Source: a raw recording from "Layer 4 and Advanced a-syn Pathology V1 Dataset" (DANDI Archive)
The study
Alpha-synuclein preformed fibrils (PFFs), which seed Lewy-like aggregates, were injected into mouse primary visual cortex (V1). Neuronal calcium was then imaged in vivo, in layer 4 (Scnn1a-Cre:GCaMP8s mice, 3-6 months after injection) and at a later stage (Thy1-jRGECO1a mice, 11-13 months).

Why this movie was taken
It is one of many runs collected to follow V1 activity; this one is a spontaneous run at 3 months in a live Scnn1a-Cre:GCaMP8s mouse. The file does not say whether the mouse received fibrils or was a control. Two-photon imaging; GCaMP8s, mainly in layer 4 excitatory neurons, brightens when they fire and does not label aggregates. Left: fluorescence, fixed contrast. Right: same field, dF/F against each pixel's 30th percentile in this clip, 0% (black) to +58% (white); fine speckle is noise, embossed edges are tissue motion. Clip 0-59.6 s, 150 frames, about 0.4 s apart, each averaging 4 raw frames (10 Hz), so brief events are blurred. It is an excerpt (raw frames 55-654 of 3000), rigidly aligned, resized and smoothed; bleaching is not corrected. Scale not recorded; orientation may be rotated or mirrored. The excerpt was not chosen for its content and may be uneventful.

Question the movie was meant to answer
What spontaneous calcium activity, if any, occurs in this field, where and when, and is it isolated or shared between cells?

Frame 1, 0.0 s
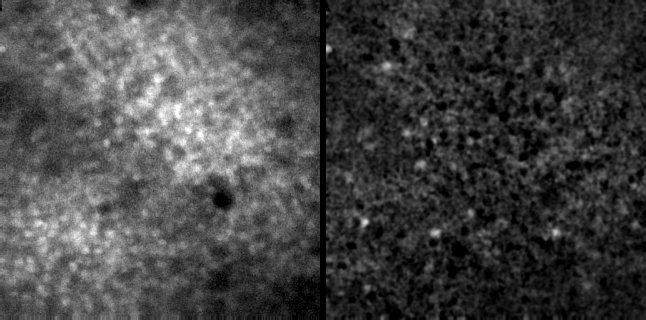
Layer 4 of mouse visual cortex is the main target of visual thalamic input, and its Scnn1a-Cre excitatory neurons also excite one another and pass activity on to layer 2/3, with local interneurons holding them in check. When one of these neurons spikes, calcium enters through voltage-gated channels, binds GCaMP8s and raises its fluorescence; the rise takes tens of milliseconds or less, the decay longer, so each 0.4 s frame merges closely spaced spikes. With no stimulus given, any activity must come from thalamic drive, recurrent excitation or shifts in arousal. The run asks whether cells fire alone or together; the sensor cannot show alpha-synuclein aggregates, and the animal's treatment is unknown.

At the start somatic firing looks sparse. A handful of compact, soma-sized spots, well separated across the field, stand above their own baseline in dF/F, probably individual neurons that have just fired, though a single frame cannot separate all of them from noise. The neuropil between them is not at its floor: it already sits about 8% above its baseline for this clip, so some diffuse background activity is probably present, although one frame cannot show whether it is rising. Resting fluorescence is densest in two broad patches, probably reflecting uneven expression or optical access rather than firing, and the round, unlabelled hole is probably a blood vessel cut across.

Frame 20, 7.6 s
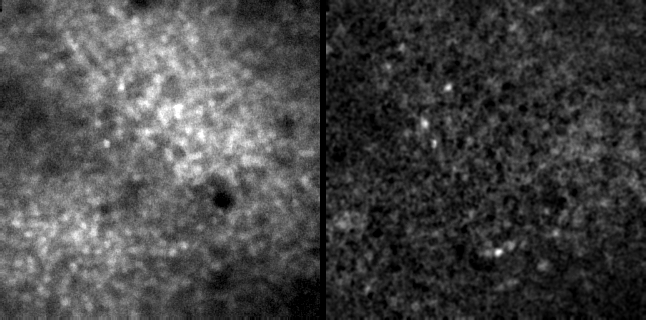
Single neurons are active at different times, with no network-wide burst. The cell toward the lower right in dF/F stays raised through 6.4 s and dims by 7.6 s; GCaMP8s signals usually decay within about a second, so it was probably firing repeatedly, though slow focus drift could also hold a spot bright. Its persistence, and that of another lower cell that fades more gradually, supports reading these spots as real activity. Another initially active cell drops out by 2.4 s, and one on the right brightens at 1.2 s, goes quiet, then brightens again at 5.2 s.

Left of centre, three nearby cells become active within about two seconds and then overlap. One peaks first, at 5.2 s; the other two rise almost together at 6.0-6.4 s and hold, so there is no clean relay from one cell to the next. Shared input or recurrent excitation could explain the grouping, but one episode may be chance. By 7.6 s another cell below the vessel is bright, with weaker signal beside it. The neuropil dips near 2.4 s, then climbs to a peak near 6.0 s, mostly on the right, and is lower again by 7.6 s: perhaps mild shared input or an arousal shift, but motion or focus change could also do this.

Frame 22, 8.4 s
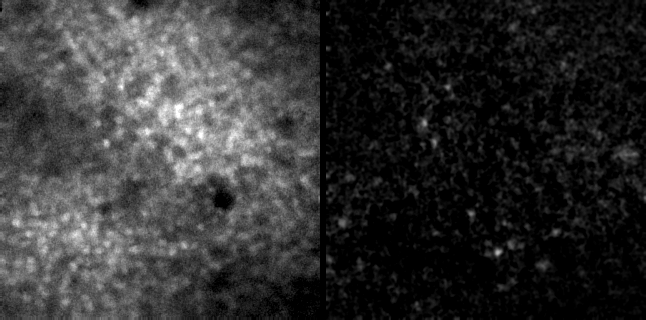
Activity is subsiding across the network. The weak neuropil signal falls at 8.0 s and is lower still at 8.4 s, fading last on the right, so the earlier rise was transient. Neuropil signal pools many dendrites and axons, so their shared input probably waned and GCaMP8s released its calcium within about a second; a small focus shift or brain movement could also dim the whole field.

The three cells left of centre dim, but not equally. Much of the drop in two of them is lost surrounding signal, because they keep most of their contrast over local tissue and are probably still firing or only slowing. The third loses about half of its own contrast, so its firing has probably slowed or stopped. The cell below the vessel also fades yet remains among the brightest, so its calcium is not fully cleared or it is still firing a little.

A small spot beside that cell, on the side toward the vessel, lingers faintly. It was already weakly raised at 7.2-7.6 s, so it is better read as a weakly active neuron left exposed by the falling background than as a new event. A patch near the right edge also brightens, but its elongated, changing shape could equally be neurite activity or motion.

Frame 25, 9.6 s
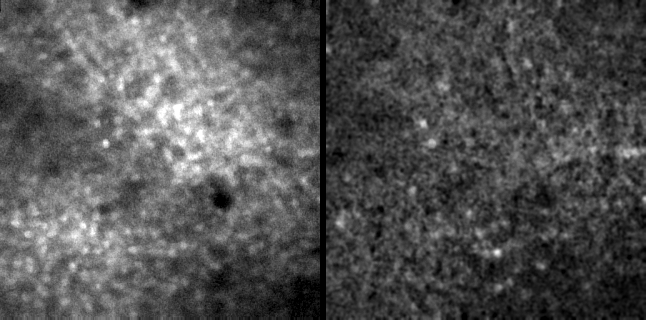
The local network shifts from sparse, cell-by-cell activity to a weak rise shared across the whole field. Neuropil signal recovers slightly at 8.8 and 9.2 s, then climbs by about 11% in one step at 9.6 s, everywhere at once and slightly more on the left than the right. Many dendrites and axons probably took up calcium together, from common thalamic or recurrent input or an arousal shift. However, the tissue slips sideways a little in the same step, so a change in depth could cause part of the rise. In awake mice, body movement can both raise V1 activity and shift the brain.

Two of the three cells left of centre, and the cell below the vessel, still stand out above the raised background. At least these probably kept firing, if more slowly, although motion blurs their exact timing.

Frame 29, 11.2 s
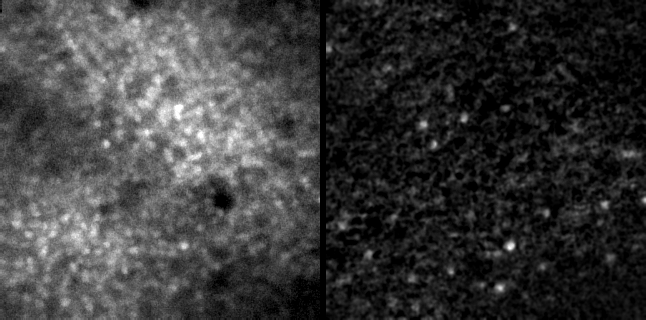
The network moves from a weak shared rise to loosely grouped firing of scattered neurons. Neuropil signal dips at 10.0 s, rebounds at 10.4 s, then falls to well below its 9.6 s level by 11.2 s. Over the same period, several somata brighten at 10.4-10.8 s: the upper cell of the left-of-centre pair, then the lower one, a neighbour just to their right, others nearer the vessel, and cells on the right and below. Common thalamic or recurrent input probably brought them near threshold, with only a sparse subset spiking.

The brightest signal below the vessel now comes from a new cell beside the earlier one. It appears at 10.4 s, peaks at 10.8 s and is also visible in raw fluorescence, while the earlier cell fades.

At 11.2 s many of these somata stay raised although neuropil has collapsed, so their activity is not merely background. Still, the abrupt field-wide swings, with streaky edges at 11.2 s, leave movement or refocusing as a partial explanation.

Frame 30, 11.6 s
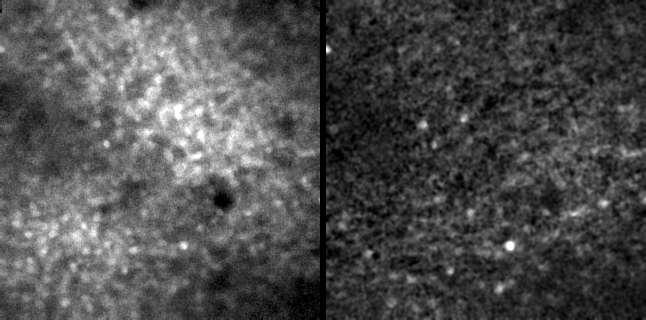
The shared neuropil signal returns within one 0.4 s frame, strongest around and to the right of the vessel, while most somata do not brighten with it. If this is calcium, many small dendrites and axons are active together while few labelled cell bodies in this plane add spikes. The fine pattern of resting somata stays the same and gains less than the average fluorescence, as expected if part of the rise is diffuse signal between the cells rather than a uniform brightness change or a different plane. That makes neuropil calcium the likelier source, although a small movement cannot be excluded.

The newer cell below the vessel remains the brightest, so it is probably still firing. Its lower neighbour fades, as do the lower cell of the left-of-centre pair and the one beside the vessel; the pair's upper cell and the neighbour to its right persist. These cells, active together at 10.4-10.8 s, are now falling out of step.

Thin streaks below and right of the vessel and near the right edge could be active neurites, but their elongated shape also fits motion.

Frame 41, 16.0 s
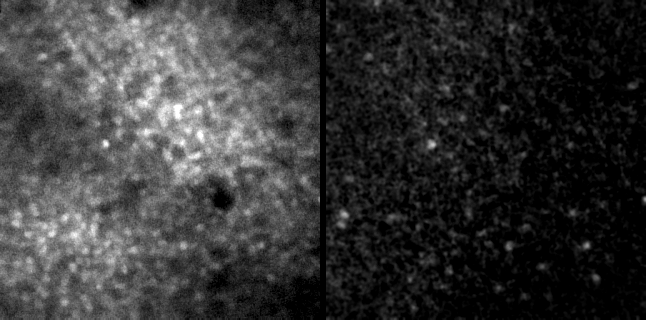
Activity passes from one small set of neurons to another, with no burst shared by all. The cell below the vessel stays bright to 12.4 s, then fades in steps, so its firing probably slows. A cell to its right appears weakly at 13.2 s, is bright by 13.6 s and stays bright through 15.2 s, too long for one brief spike burst, so it probably fires repeatedly. Left of centre, the pair's upper cell fades, while the cell just below and to its right strengthens at 16.0 s, also in raw fluorescence. Two adjacent cells at the far left emerge from about 14.4 s, perhaps through shared input.

Neuropil dips at 13.2 s, rebounds at 13.6 s and falls far at 16.0 s, mostly on the right. The fine pattern of resting somata hardly changes through the fall at 16.0 s and dims less than the average, so waning calcium in dendrites and axons fits better than a move to another plane, though a small tilt could still contribute. The left-of-centre cell brightens against this fall, supporting real firing, while the right-hand cell's dimming at 16.0 s partly reflects the lost background.

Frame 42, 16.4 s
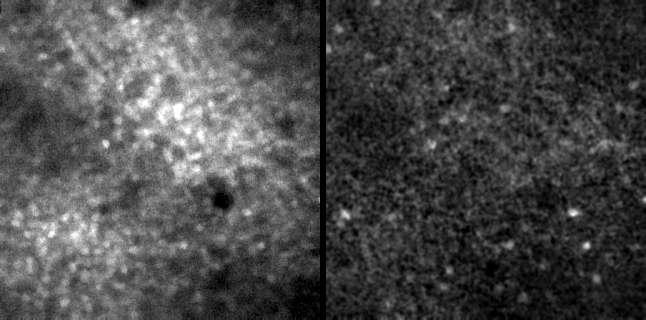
Neuropil signal rebounds within one frame, by about 9% overall and most strongly above and right of the vessel. The vessel's outline and the pattern of resting somata stay essentially unchanged while the diffuse signal recovers, so renewed shared activity in dendrites and axons is the likelier cause; a small change in depth or tilt cannot be excluded.

Against this background, a neuron just below and right of the vessel, faint at 16.0 s, becomes one of the brightest and also appears in raw fluorescence. Its rise far exceeds that of surrounding neuropil, so it probably fired. Its lower-right neighbour stays bright, so the two now overlap.

The left-of-centre cell dims while neuropil rises, so its gain at 16.0 s lasted little more than one frame, as a brief spike burst would. The opposite changes in soma and surroundings show that this cell is not simply following the pooled signal. At the far left, the upper cell persists while the lower fades, so this pair is not locked together.

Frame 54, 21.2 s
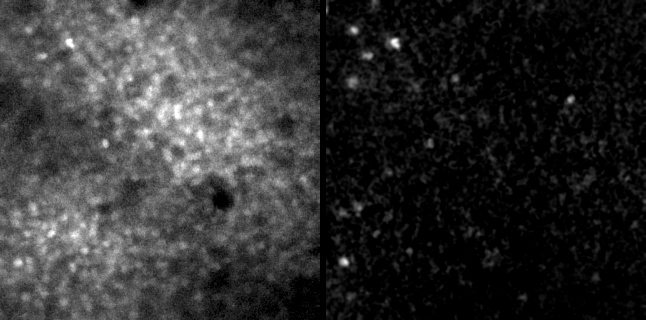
Firing keeps passing between small groups of neurons, ending with a local cluster rather than a network-wide burst. The cell just below and right of the vessel stays bright at 17.2 s, then fades. A cell between the left-of-centre neuron and the middle of the field is bright at 17.2-18.0 s and nearly gone by 18.8 s, a short transient suggesting a brief spike burst. At the far left, the persistent cell is joined by a neighbour at 18.0 s; both weaken by 20.4 s. A cell on the upper right emerges at 19.6 s, peaks at 20.4 s and is weaker at 21.2 s, while a lower-left cell stays bright.

By 21.2 s four neurons at the upper left stand out. One was already faintly active from 19.6 s; two others rise abruptly at 20.8 s, and the brightest at 21.2 s is obvious in raw fluorescence, so it probably fired strongly. Shared local input could explain the near-common start. Neuropil collapses across the field by about 9% at 21.2 s, after the first of these cells had already brightened, so the drop does not create the cluster. The tissue also shifts slightly sideways, so movement may distort the relative brightness of these cells.

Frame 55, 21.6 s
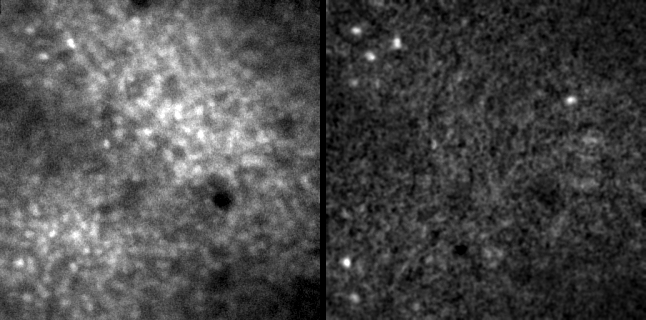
The upper-left neurons remain active as the neuropil signal returns, so their firing looks genuine. Three of the four stay clearly above background. The strongest at 21.2 s has dimmed and its profile has stretched, while the one below and to its left is as bright or brighter; the lowest fades. The three probably share some drive, but their calcium levels are not changing in step. The cluster outlasts the neuropil dip, so a momentary change of plane explains it poorly.

Neuropil rises by about 12% in one step, everywhere in the field. Many dendrites and axons probably became active together, but somata on the left shift slightly sideways and the vessel's edge becomes less sharp, so the brain is moving at the same moment. An arousal shift with body movement could do both, and so could a change in imaged depth.

The upper-right neuron brightens well beyond its surroundings, so it probably fired again. The lower-left cell stays bright, and a weaker neighbour emerges below it.

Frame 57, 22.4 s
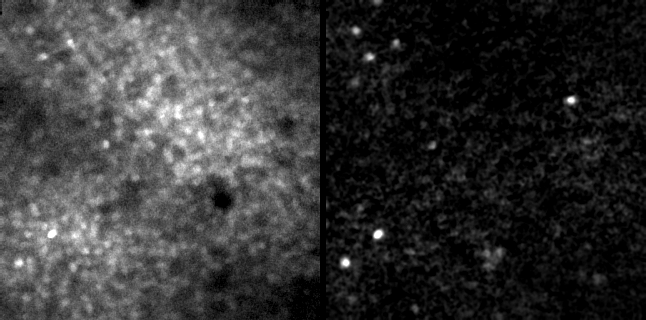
A new neuron joins the sparse activity at the lower left: a cell just above and right of the persistent lower-left neuron goes from background at 21.6 s to very bright at 22.0 s, and stays bright at 22.4 s. The abrupt rise, also obvious in raw fluorescence, suggests a burst of spikes. Holding that level while the neuropil collapses makes background signal a poor explanation. Its neighbour was already active, so they overlap without starting together, while the weaker cell below fades.

At the upper left, the strongest cell of 21.2 s keeps fading, probably as its firing slows and calcium clears. The other two dim less, so the cluster is changing cell by cell. The upper-right neuron stays bright.

Neuropil rises slightly at 22.0 s, then falls by about 12% in one frame. The pattern of resting somata is unchanged across the fall, so the same plane is in view, and a loss of shared calcium signal in dendrites and axons is the likelier reading. A drop this fast needs the pooled activity to stop almost at once, which GCaMP8s can follow.

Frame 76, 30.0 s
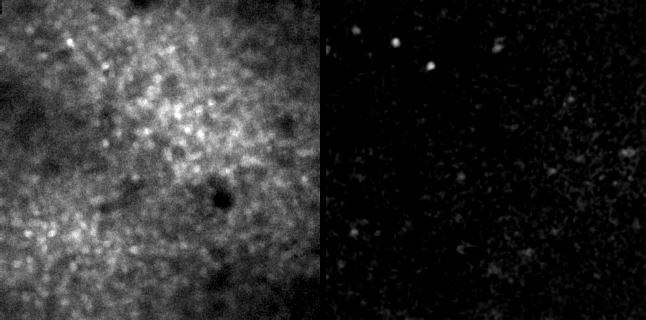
Activity leaves the lower left and settles among upper-left and upper-middle neurons. The lower-left pair dims by 23.6 s and is nearly gone by 24.8 s, during a deep neuropil low at 24.0-24.8 s. At 25.2 s neuropil recovers by about 14% in one frame, and two upper neurons well apart, one near the upper left and one upper-middle, light up in that same frame. The lower cell of the lower-left pair returns weakly at 25.6-26.0 s, while its partner stays dark. This is a small group starting with the field-wide signal, as common thalamic or recurrent input or an arousal shift could produce, but most somata do not join.

The upper-left cell that was fading at 22.4 s is bright again by 22.8 s and stands out in every later view, even through the neuropil low, so it probably fires repeatedly. Its left neighbour weakens in the low, strengthens sharply by 25.6 s, then declines. A cell to the left of the silent lower-left partner becomes bright at 28.0 s and has faded by 30.0 s. Another between the persistent cell and the upper-middle one jumps from background at 28.0 s to bright at 28.4 s and is still strong at 30.0 s, against falling neuropil. Outside the 25.2 s event, timing is staggered, suggesting mostly individual firing.

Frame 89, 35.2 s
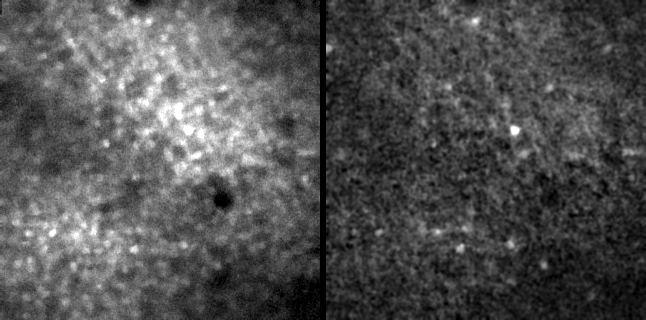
Activity leaves the upper-left neurons and passes to cells below-left of the vessel, then to one near the middle of the field. The persistent upper-left cell dims by 30.8 s and is lost in the background by 32.8 s. It stays dark at 35.2 s despite bright neuropil, so its long run of firing has probably ended. The upper-middle cell peaks near 30.8 s and is gone by 32.8 s, apart from a weaker return at 33.6 s.

Below-left of the vessel, one cell stands out at 33.6 s and its left neighbour at 34.4 s, a staggered pair that may share input. The central neuron is only faint at 33.6-34.4 s, then becomes the brightest by 35.2 s, also in raw fluorescence. Its rise far exceeds its surroundings, suggesting a spike burst.

Neuropil brightens by about 9% across the field in the same frame, regaining the level of its early peaks, so its lower values before this are not simply lost sensor to bleaching. The pattern of resting somata stays the same, which favours shared input or arousal exciting many dendrites and axons over a change of plane, but most somata do not join in.

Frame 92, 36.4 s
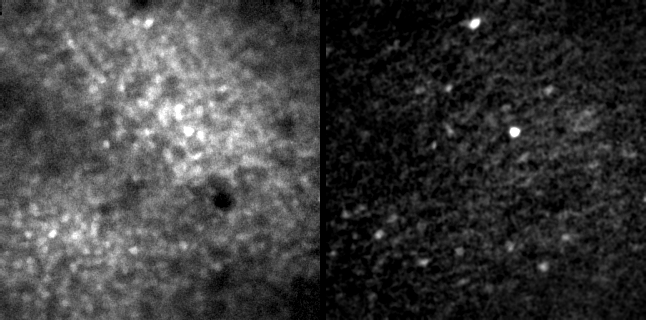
Firing concentrates in two widely separated neurons while the shared signal fades. The central neuron stays at the top of the dF/F display through 36.4 s, and its saturated area is slightly larger from 35.6 s. That is long for one brief spike burst, so it probably keeps firing, although saturation hides any change in rate. Its strength as neuropil collapses argues against the refocusing at 35.2 s as the main cause.

A neuron near the upper edge, weakly raised at 35.2 s and no stronger at 36.0 s, jumps to very bright at 36.4 s, also in raw fluorescence, probably a new spike burst. It starts over a second after the central cell, so the two overlap without a common onset.

Below-left of the vessel, the cells dim with the neuropil, while the lower-left neuron stays modestly active. Neuropil falls from 35.6 s; waning shared input could explain this, but the vessel's edge softens slightly and streaks appear at 36.0 s, so movement probably contributes.

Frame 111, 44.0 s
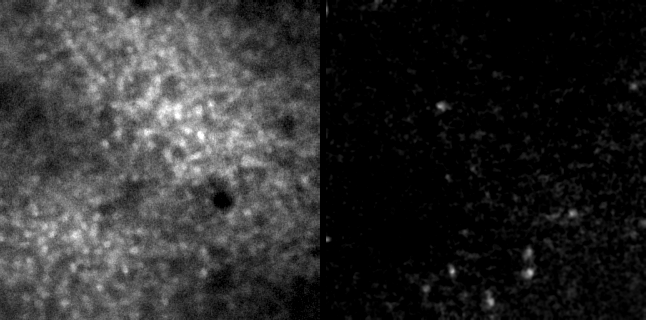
The network falls quieter overall, with firing passing between a few separate neurons. The central cell dims in steps from 37.6 s, is only faint at 40.0-41.6 s and is gone by 42.8 s. That is slower than GCaMP8s alone would usually decay, so its spiking probably tapered off. The upper-edge cell fades by about 40.0 s.

A far lower-left cell and one against the vessel's right side light up in the same frame at 37.2 s, then weaken by 38.8 s, suggesting brief bursts, although vessel movement could contribute to the second. A cell below-left of the vessel rises within about a second, is bright from 38.0 s and lasts to about 41.2 s, so it probably fires repeatedly. Around 39 s a left-of-centre cell and one near the upper-left edge join it for one to two seconds. By 43.2-43.6 s a cell below the vessel has risen strongly over its dark surroundings, and others near it are modestly active at 44.0 s. An upper-left cell has strengthened from about 41.6 s.

Neuropil stays low, almost absent at 41.6 s and lowest at 42.0-42.4 s, where almost no soma stands out either. The vessel's outline stays defined and resting somata keep their pattern, so blurring is not the cause. Bleaching is a poor main explanation, since neuropil had regained its early peak level at 35.2 s; shared input has probably waned, though a depth change could add to it.

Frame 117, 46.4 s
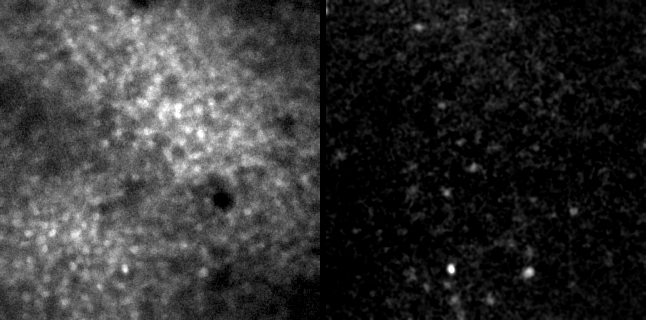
Two already active neurons in the lower field strengthen together as a brief neuropil signal sweeps the whole field. The cell below the vessel brightens by 44.8 s. The other, well to its left, jumps from weak to very bright at 45.2 s, also in raw fluorescence, while the first intensifies further. Both stay bright after neuropil collapses at 45.6 s, so background or a momentary refocus explains them poorly; they probably fired spike bursts. A common thalamic or recurrent input, or an arousal shift, could have driven them and the neuropil together, but one coincidence is weak evidence of coupling. By 46.4 s the cell below the vessel is dimming while the other holds, so their calcium levels diverge.

The upper-left neuron vanishes at 44.8 s, returns with the neuropil at 45.2 s, then dims; renewed firing or a depth shift fits. Two central cells emerge weakly from 45.6-46.0 s, after the field-wide rise, suggesting separate, modest firing. Most other somata never join in.

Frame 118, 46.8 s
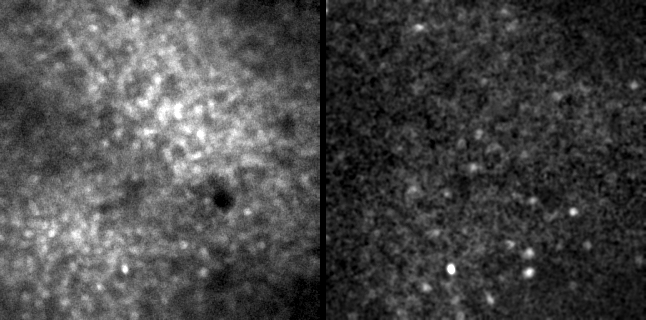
A small group of neurons around and below the vessel becomes active as neuropil signal rises across the field within one frame. The cell just below and right of the vessel goes from faint to bright, also in raw fluorescence, and one immediately above the already active cell below the vessel does the same. Both gain far more than their surroundings, so they probably fired spikes. Shared thalamic or recurrent input could have brought them to threshold while exciting many dendrites and axons, but a shift in tissue depth could also lift the whole field. Weaker spots nearby, including one against the vessel's left side, are less certain because the vessel edge may have moved.

The strong cell well to the left stays saturated, probably still firing, though saturation hides any change. The cell below the vessel is little changed once the raised background is considered. Of the two central cells, the lower one sinks toward background, so even this grouped activity recruits only a sparse subset.

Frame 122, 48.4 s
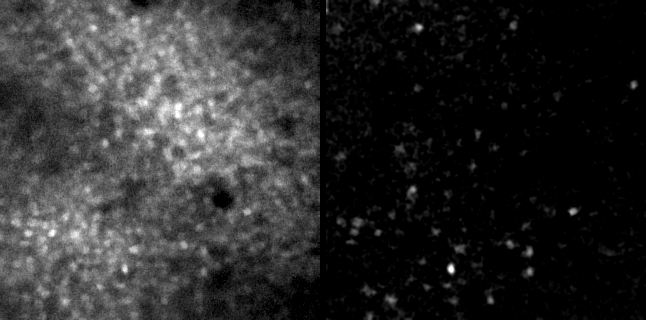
After the brief grouped activity, the network returns to staggered firing. The left-of-centre cell jumps from faint to bright at 47.2 s, holds at 47.6 s and then dims. A cell near the lower edge brightens within one frame at 47.6 s and is already weaker at 48.0 s, which suggests a brief spike burst. An upper-field cell also rises at 47.6 s and fades by 48.4 s. These neurons lie far apart, so any shared drive recruits scattered cells rather than one local cluster.

The strong lower-field cell stays saturated until its bright area shrinks slightly at 48.4 s, so it is probably still firing. The pair below the vessel dims gradually, as expected if spiking slows and calcium clears.

Neuropil falls first and furthest on the right, then across most of the field, while weak spots emerge at the far lower left. Waning shared input could cause the loss, but this uneven pattern also fits a tilt or depth shift, even though the vessel stays sharp.

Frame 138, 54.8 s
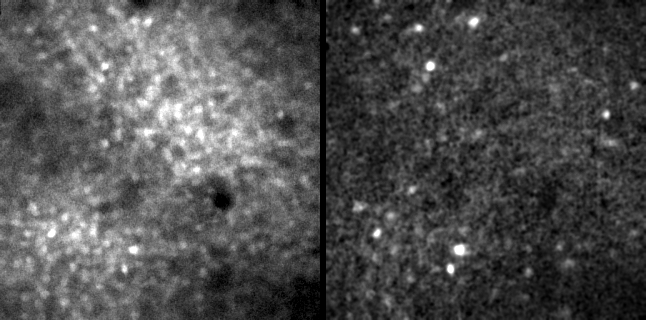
The network keeps handing activity between separate neurons, several of which fire for seconds rather than in brief bursts. The strong lower-field cell dims by 49.6 s and is weak at 50.4-51.6 s, while its upper-right neighbour goes from background to bright by 50.4 s, also in raw fluorescence. The first is bright again by 52.8 s, so the two then overlap. Local excitation could link them, but their staggered timing does not show it. The cells below the vessel fade after about 51.6 s.

An upper-left neuron emerges at 51.6 s and stays very bright from 52.8 s, with a weaker neighbour. A right-hand cell is bright at 52.8 s, then declines.

Neuropil almost vanishes at 50.4 s, just as the new lower cell is strong, so firing in these somata does not depend on the shared signal. Its broad return at 54.8 s, when an upper-edge and a far-left neuron also stand out, could reflect common input or depth change; bleaching alone cannot explain the earlier lows.

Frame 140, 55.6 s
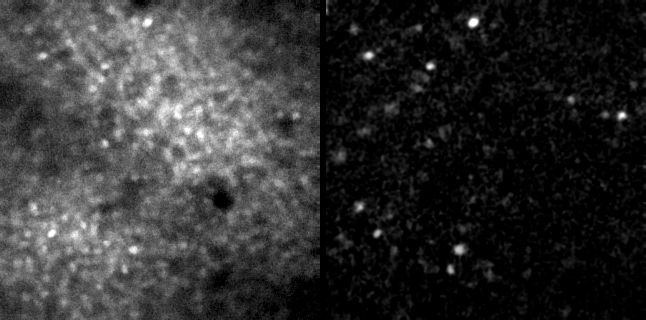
Firing moves to other neurons while the shared signal collapses. Neuropil falls at 55.2 s and nearly vanishes by 55.6 s, most completely in the centre and on the right, while the vessel stays well defined. Waning common input fits, but so does a small depth change.

Against this loss, the upper-edge neuron strengthens in both steps, also in raw fluorescence, so it is probably firing more. A far upper-left cell goes from background at 55.2 s to bright at 55.6 s, suggesting a fresh spike burst. On the right, one cell fades as its immediate neighbour appears and brightens. Other somata do not shift by that distance, so these are probably two cells with offset activity.

The two lower-field neurons and the persistent upper-left cell look dimmer, but most of that is lost background. Measured against nearby tissue, none has weakened at 55.2 s, and the upper-left cell and the upper of the lower pair still hold most of their signal at 55.6 s, so both are probably still firing. Only the lower one drops clearly at 55.6 s, as slowing spikes and calcium clearance would cause. Opposite changes in different somata again argue against a burst shared by all.

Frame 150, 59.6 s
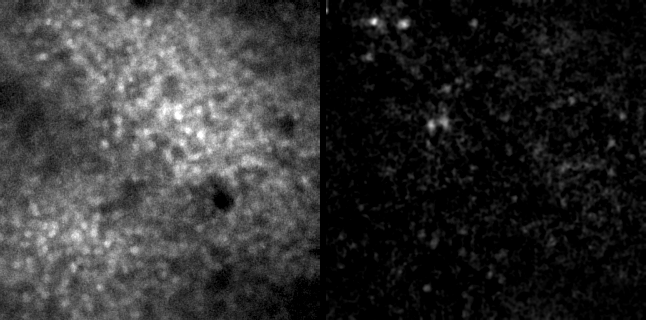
The network falls to a lull, then a few other neurons take over. The upper-edge neuron holds its signal through 56.8 s and fades over the next two seconds, so its firing probably tapers off. The far upper-left cell dims from 56.4 s, fitting the brief burst suggested earlier, and the right-hand and lower-field cells sink by 58.4 s.

Neuropil signal lingers at the lower left at 56.4 s and nearly disappears at 57.6-59.2 s. Less shared input is the likeliest reason, with a depth change possible; bleaching is not, since neuropil had reached its early peak level again at 54.8 s. A left-of-centre neuron, raised from about 56.8 s, persists through this low, so it is probably firing independently of the shared signal. Two cells near the upper-left edge emerge from 57.6-58.4 s and strengthen by 59.6 s. In that last frame neuropil jumps by about 16%, the largest single step of the clip although it starts from the floor, and the left-of-centre cell gains an active neighbour. Local shared drive is possible.

Across the clip, somatic activity is sparse and staggered with occasional small groups, and no burst recruits most cells. The shared neuropil swings mostly leave the pattern of resting somata unchanged, so they are probably largely calcium, with movement mixed in at a few moments.

